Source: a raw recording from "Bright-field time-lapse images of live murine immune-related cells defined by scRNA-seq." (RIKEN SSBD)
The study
Single live mouse cells were filmed in bright field (Nikon Ti2-E, 20x objective), then isolated by an automated cell picker and profiled by single-cell RNA sequencing, which gave each cell its type. One set covers three cell lines (T cell, leukemia, hematopoietic progenitor); the other covers primary blood CD4+ T, CD8+ T and B cells.

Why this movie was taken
It is one of many single-cell recordings that pair label-free images with a sequencing-defined type. This cell was assigned to the T cell line; the three lines were probably imaged as a mixture (inferred from the file name). No treatment, stimulus or control is recorded; medium, temperature and substrate are unknown. One greyscale panel, one focal plane: brightness is optical contrast and depends on focus, not a reporter. 30 frames, 1 min apart, 0 to 29 min, none dropped or averaged. The 32 x 32 µm crop was enlarged 4x (0.08 µm per pixel as shown; original 0.32 µm), so enlargement adds no real detail. The crop appears to be re-centred on the cell in each frame (inferred), so travel across the dish cannot be read.

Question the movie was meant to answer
The record states none specific to this movie; what can be asked is how this cell's outline, size and internal bright-field texture behave over 29 min, and whether they change at all.

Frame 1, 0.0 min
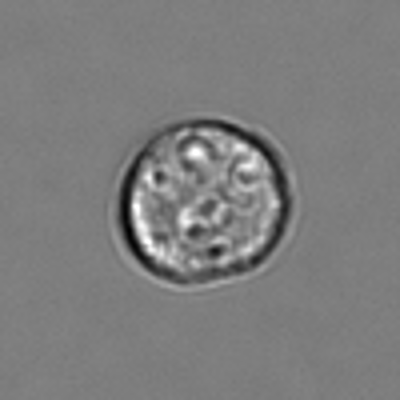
A T-cell line cell is a cycling lymphocyte: a large nucleus fills much of the body, with mitochondria, vesicles and lipid droplets packed around it. A cortex of actin and myosin under the plasma membrane sets its shape. In other work, T cells round up when cortical tension dominates, and polarise with a leading edge and a trailing uropod when adhesion or chemokine signals break that symmetry. Here no stimulus is recorded, so the movie probes the cell's spontaneous behaviour: whether the cortex stays quiet, and how the organelles rearrange over half an hour.

At the start the cell is rounded and unpolarised, about 13 µm across, larger than a resting mouse blood T cell (roughly 6–8 µm) and in keeping with a growing line. Its smooth, continuous edge, without blebs, lamellipod or uropod, points to an intact membrane under fairly even tension; one side is slightly flattened, perhaps from local cortical slack or contact. Inside, several round, refractile bodies about 1–2 µm wide are probably vesicles, vacuoles or lipid droplets, though some could be nucleoli, since the nuclear boundary cannot be traced. The cell looks intact, but one frame cannot establish its viability or cell-cycle stage; roundness alone does not mean mitosis.

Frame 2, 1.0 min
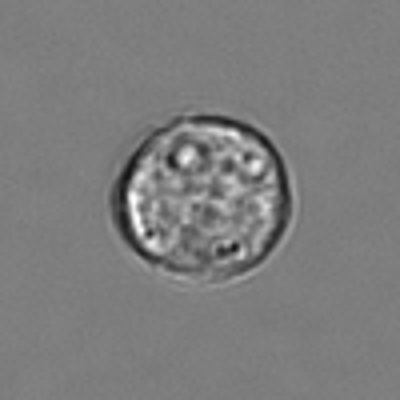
The T cell's cortex stays pliable and is reshaping within a minute: the flattened side has rounded out, while the opposite shoulder is straighter and a low bulge shows on the flank beside it. The body is wider by about 0.7 µm and no shorter, but its lower margin is faint, so swelling is not shown. In other cells, cortical actin turns over within a few tens of seconds (PMC6080608), so small local imbalances in tension probably suffice. The short-lived flattening weakens the idea of a stable contact there. This shallow asymmetry is not yet a lamellipod or uropod.

Inside, the largest refractile body persists, shifted by just under 1 µm, while the central bodies lose contrast and a dark granule near the edge now appears as a pair. If correctly matched, the refractile body and that granule have both swung about 15–17° around the cell centre in the same sense, so the cell may have turned slightly; motor transport and cytoplasmic agitation could add to this. Movement through the focal plane could explain the fading and pairing, so neither demonstrates organelle loss or division.

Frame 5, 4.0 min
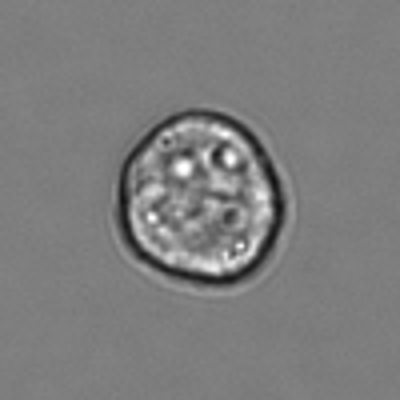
The T cell has put out and withdrawn a shallow protrusion within about two minutes, so its cortex is active but not committed to a direction. By 3.0 min a broad, low-contrast bulge extends from one flank beyond the denser body; by 4.0 min a continuous, smooth edge has replaced it. Actin-driven ruffling or a broad bleb retracted by myosin could both do this; bright field cannot separate them. The cell's long axis has swung from crosswise to lengthwise, about 14 by 13 µm each time, so this looks like redistribution of cytoplasm rather than swelling.

Two large refractile bodies, probably the same as before, now lie closer, about 4 µm apart instead of 5. Rigid turning in the focal plane cannot explain that alone; tilting, cytoplasmic flow or motor transport probably contributes. A paired granule near the edge has gone from dark to bright, which favours a change in focal depth over a change in its contents.

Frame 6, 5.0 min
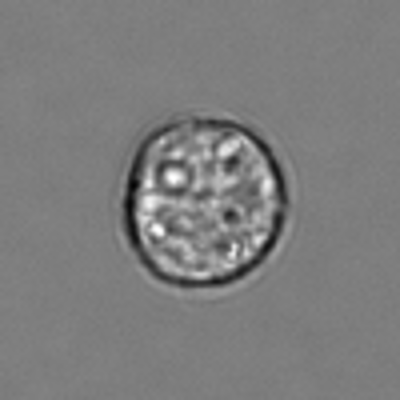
The T cell is evening out only part of its cortex: the flank that was straight at 4.0 min, beside the second refractile body, has rounded out, but the flank across the cell has straightened instead. The body therefore stays slightly elongated, about 14.0 by 13.1 µm against 14.3 by 13.3 µm a minute ago, and has not yet relaxed to a sphere. Tension shifting from one stretch of cortex to another would do this, which fits an active cortex that still has not settled on a front and rear. The edge is also thinner, so a focal change could account for the small decrease, and volume loss is not shown. The edge fades briefly at two places without any bleb or escaping material, so local membrane tilt or focus is likelier than rupture.

The two large refractile bodies have separated again to nearly 5 µm, so their approach was reversible rather than a step toward fusion. One stays round while its partner becomes an oblong bright-and-dark pair. Both, and a granule on the straightened flank, swing about 10–20° in one sense around the cell centre, while a dark body deeper in the cell and a granule pair at the lower edge hardly move. The cell or much of its interior probably turned, with tilt or local cytoplasmic movement making the shifts unequal.

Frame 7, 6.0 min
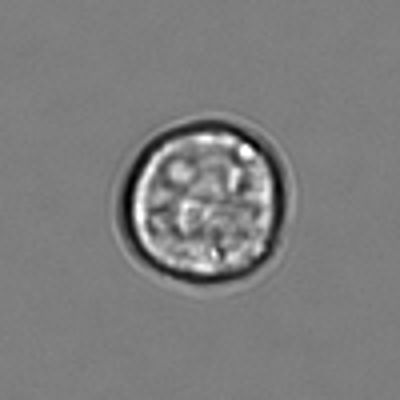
The T cell rounds up this minute: the elongation still present at 5.0 min is gone, and the body is now about 13.3 by 13.1 µm, the most even outline so far, with no protrusion. The cortex is still not quite uniform, because one flank has straightened and meets its neighbour at a blunt corner, probably a small local difference in tension or a contact. The edge is continuous again, which supports the view that its earlier gaps were tilt or focus, not rupture. It is also thicker, with a stronger inner rim, so focus has shifted and the size cannot be compared closely.

Inside, the large round refractile body persists but is fainter, and the dark deep body is no longer seen; focus explains both better than loss. If the bright granules near the edge are the same ones, they and the round body have all moved by roughly 15–20° in one rotational sense, opposite to the swing of the minute before. The cell probably rocked back as a unit, with tilt or organelle motion added.

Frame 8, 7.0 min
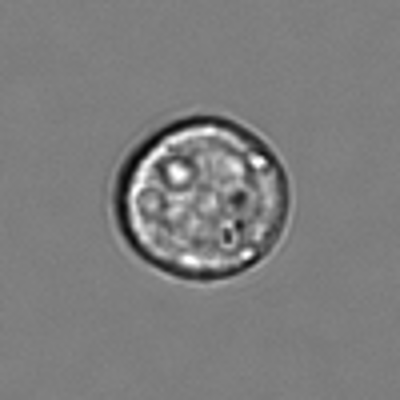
The T cell is pushing its cortex outward again: the flank that was straight a minute ago is now a broad, shallow bulge, with a smooth, low-contrast zone outside the granular interior. The projected outline has grown to about 13.9 by 13.3 µm, mostly toward that side. This recalls the 3.0 min bulge, so shape activity recurs, though a shared site cannot be confirmed. A locally weak cortex yielding to cytoplasmic pressure, as in a broad bleb, could do this, as could actin-driven spreading. The thinner edge there may also reflect tilt or a thinner cell margin, so volume gain is not shown. The quick reversal makes a fixed contact at the straight flank less likely.

The large round refractile body has barely moved, while the bright granule at the bulge's base has slid about 1.5 µm along the rim, another 17° or so in the sense of the last minute, without moving outward. The turning therefore continues near the edge but not in the deeper body, which favours tilt or internal flow over rigid turning. A dark deep body is visible again, probably the one lost at 6.0 min, which supports focus rather than disappearance.

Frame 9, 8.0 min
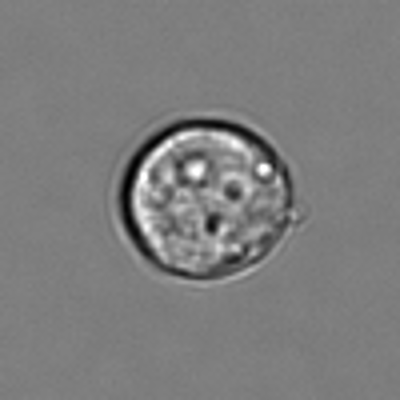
The T cell now has its sharpest local shape change so far: a tiny tuft reaches about 1 µm past the side that bulged at 7.0 min, while the neighbouring lower flank has straightened and its margin has thinned. The tuft could be a short actin-based spike, a membrane fold left as the bulge relaxes, or a particle stuck to the surface. It leaves the edge faint at its base, but the rest of the outline is intact and no contents spill out, so rupture is unlikely. The body measures about 13.9 by 13.0 µm, so the bulge persists in part, and this is not yet a uropod.

Inside, the large refractile body, the edge granule and a dark body have moved in one rotational sense, but by unequal amounts (roughly 5–25°), while the deeper dark body has not followed. The refractile body and granule have closed from about 6.5 to 5.6 µm, so cell tilt or cytoplasmic flow is likelier than simple in-plane turning. The bright granules along the lower edge have given way to dark patches, probably through focus.

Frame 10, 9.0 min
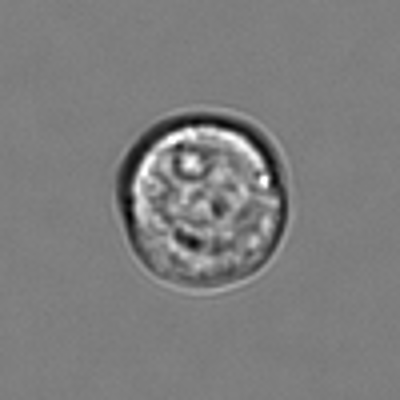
The T cell has moved its bulging to another part of the cortex: the lower margin, straightened and thin at 8.0 min, now rounds outward as a broad, smooth, fainter zone, leaving the body about 13.7 by 14.0 µm. A small step in the rim beside the edge granule marks where the sharply outlined half meets this thinner-edged half, and a blunt corner forms on the opposite flank. A weaker region of cortex yielding to cytoplasmic pressure would fit, as would cell tilt; swelling is not shown. The tuft is gone within a minute and the edge there is continuous, which fits a transient spike or fold, though a particle could have detached or left focus.

If correctly matched, two dark bodies have moved roughly 2 µm toward the bulging side, while the round refractile body and edge granule moved under 1 µm and separated to about 6 µm. This unequal movement favours cytoplasmic flow, tilt or both over rigid turning in the plane.

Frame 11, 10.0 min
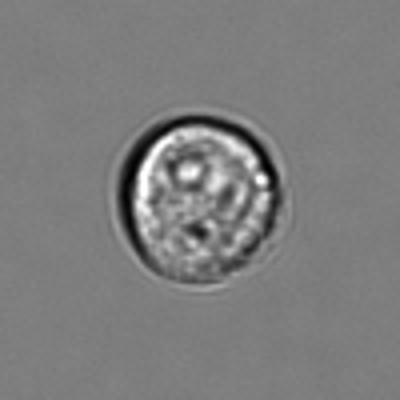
The T cell is pulling its lower bulge back in, again within about a minute. The body has shrunk in projection to about 13.2 by 13.6 µm, the blunt corner on the opposite flank has smoothed, and a thick, even rim now runs further down that side. Myosin-driven contraction of a re-formed cortex, as in bleb retraction elsewhere, could do this; a tilt back or focus change could contribute, so volume loss is not shown.

Withdrawal is uneven: on the flank below the edge granule, the margin is irregular and fragmented, with a very faint zone about 1 µm wide outside it. This could be a thin membrane fold or bleb remnant, or only a diffraction fringe. No contents spill out.

The two dark bodies have moved back about 1 µm from the lower margin, while the round refractile body has shifted about 0.7 µm toward them. The edge granule barely moves. This reversal supports cytoplasm being displaced with the bulge, though tilt could produce similar convergence.

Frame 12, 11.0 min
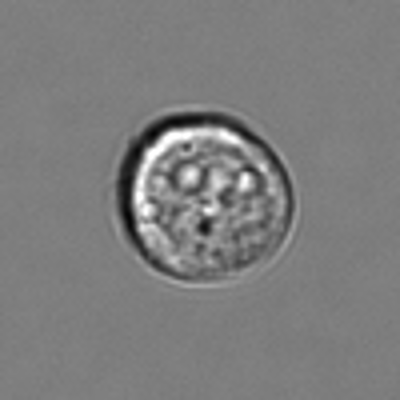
The T cell is bulging again, now on the flank below the former edge granule, whose fragmented margin has become a smooth, thin-edged curve about 1 µm further out. The body widens to about 14.1 by 13.7 µm, while the opposite flank keeps its thick rim and a shallow dip marks where the two kinds of edge meet. The new margin lies close to the faint zone seen outside the cell at 10.0 min, so that zone was perhaps thin membrane that cytoplasm has now filled, rather than only a bleb remnant or fringe. Weakened cortex yielding to pressure would fit, as would actin-driven spreading or tilt; swelling is not shown.

Fine granular texture reaches most of the bulge, suggesting cytoplasm has entered it. If the bright body inside that flank is the former edge granule, it moved about 1 µm inward as the membrane moved out, and now lies about 3 µm from the edge. The round refractile body and deeper dark bodies shifted under 1 µm, which argues against whole-cell turning in the plane.

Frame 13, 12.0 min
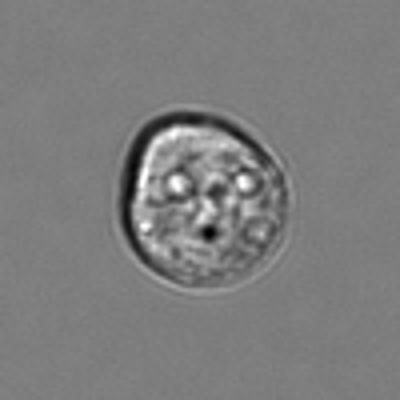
The T cell is drawing its latest bulge back in and shifting volume toward the lower margin, so its projected shape changes with little sign of net swelling. The body goes from about 14.1 by 13.7 µm to 13.3 by 14.2 µm: the bulged flank is roughly 0.5 µm further in, while the faint-edged lower margin has rounded outward slightly. Above, two straightened flanks now meet at a blunt, narrower top, and the shallow dip has become a corner. Uneven cortical contraction pushing cytoplasm toward a slacker region would do this; tilt would look similar. The wider lower end is not yet a committed front.

The round refractile body and a bright granule on its side of the cell each moved about 1.3 µm in one rotational sense, but the former edge granule stayed put, so cytoplasmic flow or tilt is likelier than rigid turning. A ringed body about 2.5 µm wide, perhaps a vacuole, now appears beneath the retracting flank. It probably came into focus rather than forming within a minute.

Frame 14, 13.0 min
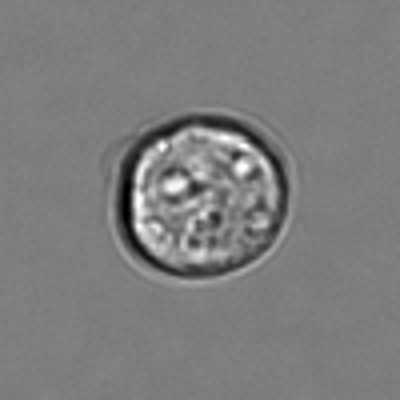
The T cell has drawn its lower bulge back in and returned to a nearly round form, so the wider end seen at 12.0 min was not becoming a front. The lower margin has regained a dark, continuous rim, the body has shortened from about 14.2 to 13.2 µm with little change in width, and the straightened flank beside the former edge granule has rounded out. Renewed cortical contraction below, pushing cytoplasm toward the slacker flank, would do this; tilt or focus could share in it. The opposite shoulder is now flatter, with a faint fringe outside it, which could be a thin fold or diffraction.

The former edge granule and the ringed body have shifted about 1 µm away from the retracting margin. Measured from the nearly stationary round refractile body, the matched bodies swing in one sense by about 5–20°, with spacings changing by about 0.5 µm or less, so partial cell turning probably adds to flow. The dense dark body has given way to several smaller spots, more likely through focus than fragmentation.

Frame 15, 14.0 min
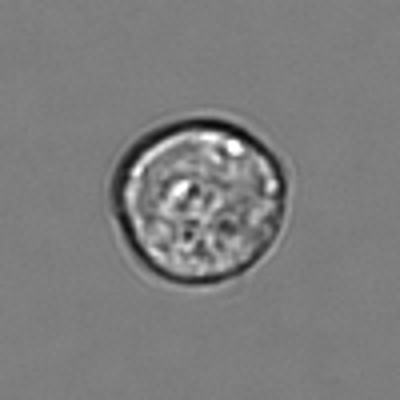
The T cell probably turned as a unit this minute while its cortex kept adjusting only locally. If the bright bodies are correctly matched, the former edge granule and the ringed body swung about 20–25° around the large refractile body, in the same sense as before, and the spacings among all three changed by no more than about 0.3 µm. This fits whole-cell turning better than independent organelle transport. The match is uncertain, because the ringed body has lost its ring and a faint patch remains near its old place. The refractile body has become a bright-and-dark pair, probably through tilt or focus.

The shoulder that was flattened at 13.0 min has rounded out and its outer fringe is gone, so any fold there was transient. A blunt corner now marks the flank near the granules, and the lower flank across the cell is straighter. At about 13.9 by 13.2 µm, the cell has hardly changed in projected size and has no lasting front or uropod.

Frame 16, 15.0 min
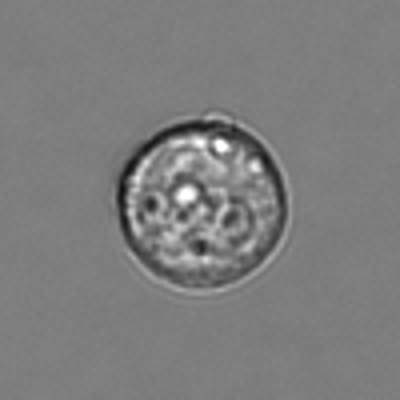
The T cell seems to keep turning, but now with tilt or internal flow added. If correctly matched, the two bright granules under the upper flank have swung another 15–20° or so around the large refractile body. Their distances from it shorten by about 0.6 and 1.3 µm, and the gap between them by about 1.1 µm. In-plane turning of a rigid cell would preserve those spacings, so it cannot be the whole explanation. The refractile body is one round spot again, which supports tilt or focus for its earlier pairing. A ringed body about 3 µm across, perhaps a vacuole, is clear in the lower half. Its dark core lies where a dark body seen there at 14.0 min would be after swinging about 15–20° in the same sense, so it is more likely that body, now ringed, than the ringed body of 12.0 min, which lay nearer the edge.

The cortex evens out to about 13.6 by 13.6 µm as the blunt corner and straight lower flank round off. A small cap, about 2 µm wide and under 1 µm high, appears outside the edge near the uppermost granule, probably a tiny bleb or membrane fold. The lower margin is rounder and fainter, as in earlier bulges, though focus could contribute.

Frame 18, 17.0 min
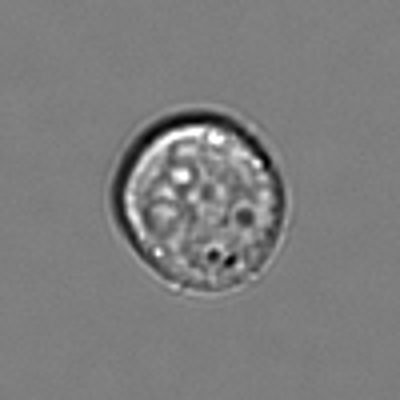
The T cell is still moving volume around its cortex without choosing a front. By 16.0 min the cap is gone and the upper margin there has rounded outward with a thin edge, while both flanks opposite the edge granule have straightened. Perhaps cytoplasm filled the cap into a broader bulge. By 17.0 min the upper margin is evenly curved with a thick rim, and the straight lower flank tapers toward a narrower lower end bearing two tiny bright nubs, possibly membrane folds. The body is about 13.8 by 14.5 µm, but the thicker rim shows focus has shifted, so growth is not shown.

The turning has largely stopped: the two upper granules moved under 1 µm, while the refractile body moved 1.5 µm upward and the ringed body's dark core about 1 µm toward its flank. Their spacing widened from about 4 to 6 µm, favouring flow or tilt. The core has lost its wide ring, so the 3 µm size given at 15.0 min probably depended on focus. Two sharp dark bodies now lie at the lower end.

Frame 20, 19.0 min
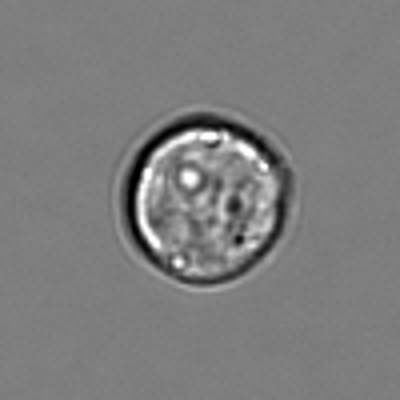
The T cell has pulled its tapered lower end back into a smooth curve, again cancelling a possible polarity. At 18.0 min, that end is still pale, between two straight flanks meeting the sides at blunt corners. By 19.0 min it has a round, continuous dark rim, and the two nubs, already gone at 18.0 min, were probably brief folds. Cortical contraction would fit. The body is about 13.2 by 13.9 µm, but its thicker rim signals defocus, so volume loss is not shown. A low, faint cap now lies outside the flank beside a bright edge granule, perhaps a small bleb where pressure meets weaker cortex, or a fold.

Inside, the ringed body's former dark core moves toward the cell centre, closing its gap to the refractile body from about 6 to 5.4 and then 4 µm. The edge granules do not share one rotation, so tilt or cytoplasmic flow is likelier than rigid turning. A pale, round body about 3 µm wide, clearest at 18.0 min, fades by 19.0 min, probably with focus.

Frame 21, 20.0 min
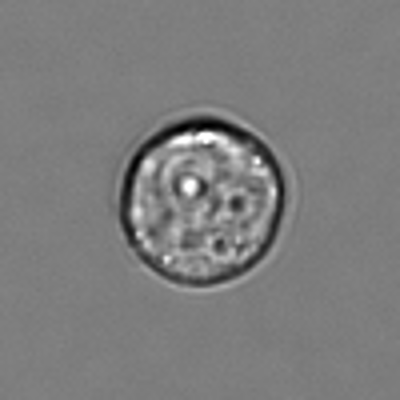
The T cell has resolved the small cap within a minute. A smooth, continuous dark rim now runs past the flank where it lay, so it was transient, as expected of a tiny bleb re-covered by contractile cortex or a flattened membrane fold. The cell stays rounded, with no front or uropod. Tension is still not perfectly even: the opposite upper flank has straightened and meets the side at a blunt corner. The body measures about 13.0 by 13.5 µm, but its rim and inner bright band have thinned, so focus has shifted and volume loss is not shown.

Inside, the refractile body moved about 0.7 µm toward the cell centre, while the dark core held its distance from it, near 4 µm, halting their approach. The upper and lower edge granules swung about 7° in opposite senses around the cell centre, which again rules out simple in-plane turning and favours tilt or cytoplasmic flow. A faint arc now curves over the refractile body, perhaps a vacuole boundary, though diffraction could draw it.

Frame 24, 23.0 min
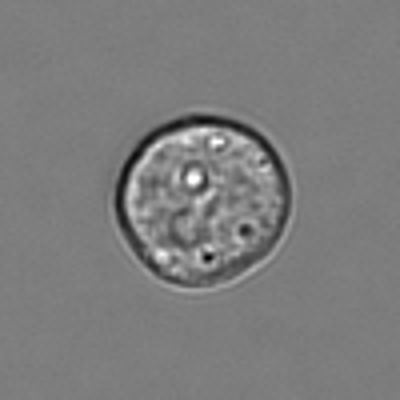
The T cell is spreading sideways, a slower reshaping than the one-minute bulges earlier. Its width barely changes at first, then rises from about 13.0 to 13.5 and 13.9 µm, while its length gains only about 0.3 µm. Cortical relaxation along the sides could do this; slight flattening toward the substrate or a focus shift could too, so swelling is not shown. At 22.0 min the flank below the upper granule is beaded and the opposite lower flank is uneven. By 23.0 min both are smooth, but the lower flank beside the dark bodies is straight and thin-edged, without a protrusion or uropod. A straight edge does not suggest a slack, bulging cortex, and tilt could thin it.

If correctly matched, the dark core first slides around the cell centre by about 25°, staying nearly 3 µm from it until 22.0 min. Only in the last minute does it move outward, by about 1.3 µm, toward the lower flank. Its spacing from the refractile body widens throughout, from about 4 to 5.8 µm. Cytoplasmic flow, motor transport or tilt could explain this. Lower granules switch from dark to bright and back, implying changing depth. The arc is gone by 22.0 min, which weakens the vacuole-boundary reading.

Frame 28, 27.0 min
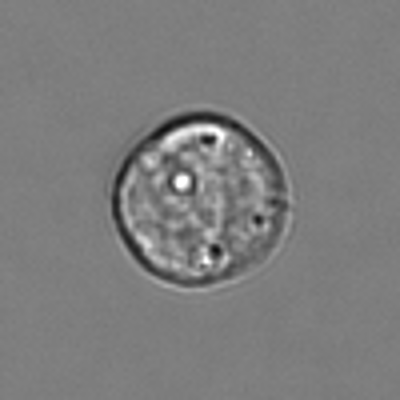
The T cell abandons its sideways spread and shifts its bulging to the top within two minutes, so the widening at 23.0 min was not sustained flattening. Its body is widest at 24.0 min (about 14.1 by 13.3 µm), narrows to about 13.3 by 13.9 µm by 26.0 min with a blunt raised cap between sloping shoulders, then rounds to about 13.8 µm each way. Local contraction pushing cytoplasm toward slacker cortex would fit, as would tilt; there is no net growth. The straight lower flank has rounded out but stays thin-edged. By 27.0 min a fine streak crosses the rim above the dark core, perhaps a fold or short spike.

The refractile body shifts under 1 µm, while the dark core fades, is lost at 26.0 min and probably reappears nearer that flank. The upper granule turns from bright to dark, so depth is changing. Two lower granules close from roughly 3 to 1 µm in the last minute, too briefly to call fusion. Rings around the refractile body come and go, which favours diffraction over a vacuole.

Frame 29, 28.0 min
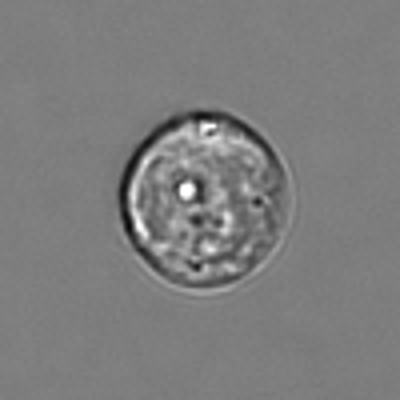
The T cell is still adjusting its top rather than settling into a sphere. The sloping shoulder has rounded out, but the body has become slightly narrower and longer, from about 14 µm each way to roughly 13.7 by 14.1 µm. Small differences in cortical tension or a slight tilt would do this; neither net swelling nor a lasting front is shown. The streak across the rim above the dark core has largely gone within a minute, leaving only a faint mark inside the edge; a brief fold or spike would do this. That flank is still thin-edged. The lower and streak-bearing sides have had the weaker rim through most of the recording, whether bulged or not, so tilt or lighting is at least as likely as a local difference in the cortex.

If correctly matched, the dark core moved about 1.4 µm along its flank and the refractile body about 0.8 µm toward the cell's lower half, closing their gap from about 6.7 to 5.6 µm, so rigid in-plane turning cannot explain it all. The close lower pair is no longer recognisable, and two small dark spots appear near the centre; focus or tilt is likelier than fusion or new organelles. The upper granule is now a bright-and-dark pair, again suggesting a depth change.

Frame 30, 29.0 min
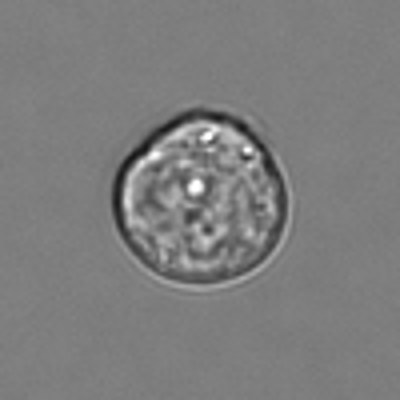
The T cell ends the recording still reshaping, and its central contents turn within a quieter edge. Its top has narrowed again into a broad, blunt cap between two straightened shoulders, much as at 26.0 min, with a shallow dent where one shoulder meets the side. Local cortical contraction pushing cytoplasm toward slacker cortex would fit. A smoother zone about 1 µm wide under the cap's rim resembles the margin of a broad bleb, though tilt could look similar. The body remains about 14 µm each way. The flank beside the dark core has regained a stronger, continuous rim, through cortical recovery, tilt or focus, though it is still fainter than the opposite side.

The refractile body and the two central dark spots, probably the same pair, swing together by about 30° in one minute, and the spacings among the three change by no more than about 0.25 µm. The dark core near the edge moves only about 0.5 µm while fading. The middle of the cell, perhaps the nucleus or a block of cytoplasm around it, probably turned more than the periphery. A bright-and-dark granule now appears beneath the other shoulder, probably through depth change.

Across 29 min, shape activity recurs without demonstrated growth or a lasting front; whether this cap persists is unknown.

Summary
This T-cell line cell behaves like a pressurised body inside a contractile cortex. Actin and myosin probably hold it near-round, while local slack lets cytoplasm push the membrane out until contraction or tension recovery evens it again. It begins rounded, with one side flattened, at 0.0 min. Broad, shallow bulges appear on one flank at 3.0 and 7.0 min, the lower margin at 9.0 min and a flank again at 11.0 min, most reversing within one or two minutes. At 12.0 min volume has shifted to a wider lower end, which is rounded by 13.0 min. A tapered lower end at 17.0 min is smooth by 19.0 min, and slower sideways spreading (20.0–24.0 min) also reverses. The top narrows at 26.0 min, has lost its cap by 27.0–28.0 min and narrows again at 29.0 min. Inside, a refractile body apparently persists. Its surroundings swing one way at 4.0–5.0 min, probably back over 5.0–8.0 min, then by roughly 60° in the first sense between 10.0 and 16.0 min. Cell turning therefore adds to tilt, cytoplasmic flow and organelle transport. No division, rupture or lasting front is seen.

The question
The movie answers this partly. The outline clearly changes: it is nearly round at 6.0, 15.0 and 20.0 min, bulged at 3.0 and 11.0 min, broad below with straight upper flanks at 12.0 min, tapered at 17.0 min and narrow-topped at 29.0 min. Most of these shapes are temporary, and the cell never polarises stably. Projected dimensions vary between about 13 and 14.5 µm, and projected area by only about 3% around its mean, without a clear trend. Area tends to be larger when the rim is fainter, so tilt and focus probably affect it, and neither growth nor constant volume is shown. The rim is fainter on the lower side and adjoining flank through most of the recording, so a thin edge there is not by itself a sign of weak cortex. Internal texture also changes nearly every minute, as 7.0, 12.0 and 29.0 min show, yet one focal plane cannot separate organelle movement from depth change. One cell cannot show whether this behaviour typifies the line: of three other recordings of it, two cells stay near-round and one becomes lobed and elongated.

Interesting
1. The cell makes bulges repeatedly, at several sites, without forming a front (3.0, 9.0, 11.0, 26.0 and 29.0 min). Its cortex may fluctuate in tension without a stabilising adhesion or chemokine cue. In other cells, blebs expand within 10–30 s and retract over 1–2 min (PMC4632591), so the reversals fit but one-minute frames miss the expansion. Control cytotoxic T cells in one study did not bleb unless Arp3 was reduced (PMC7028084), so actin-driven spreading remains open. A leukemia-line cell from a recording with the same plate number keeps a tail and ruffling front, so those conditions do not prevent polarity in every line. I am confident of the shape changes, less so of the cause. Imaging labelled actin and myosin, with blebbistatin or Arp2/3 inhibition, would separate the two; adding chemokine would test for a missing cue.

2. Smooth, granule-poor zones lie beneath the rim at 7.0 and 29.0 min. Cytosol may enter a bulge before organelles do. Confidence is low, because tilt could mimic this and the 11.0 min bulge already holds fine granular texture. Fast volumetric imaging of membrane, cortex and organelles would test it.

3. One refractile body seems to persist while its neighbours shift or vanish, and in the last minute it swings about 30° together with two dark spots while a granule near the edge hardly moves. The central contents may turn partly free of the cortex. The refractile body could be a large lipid droplet or vacuole, or perhaps a nucleolus. Persistence is likely but continuous identity is not certain. Lipid, lysosome and DNA dyes with z-stacks would identify it and separate whole-cell turning, nuclear turning and internal flow.

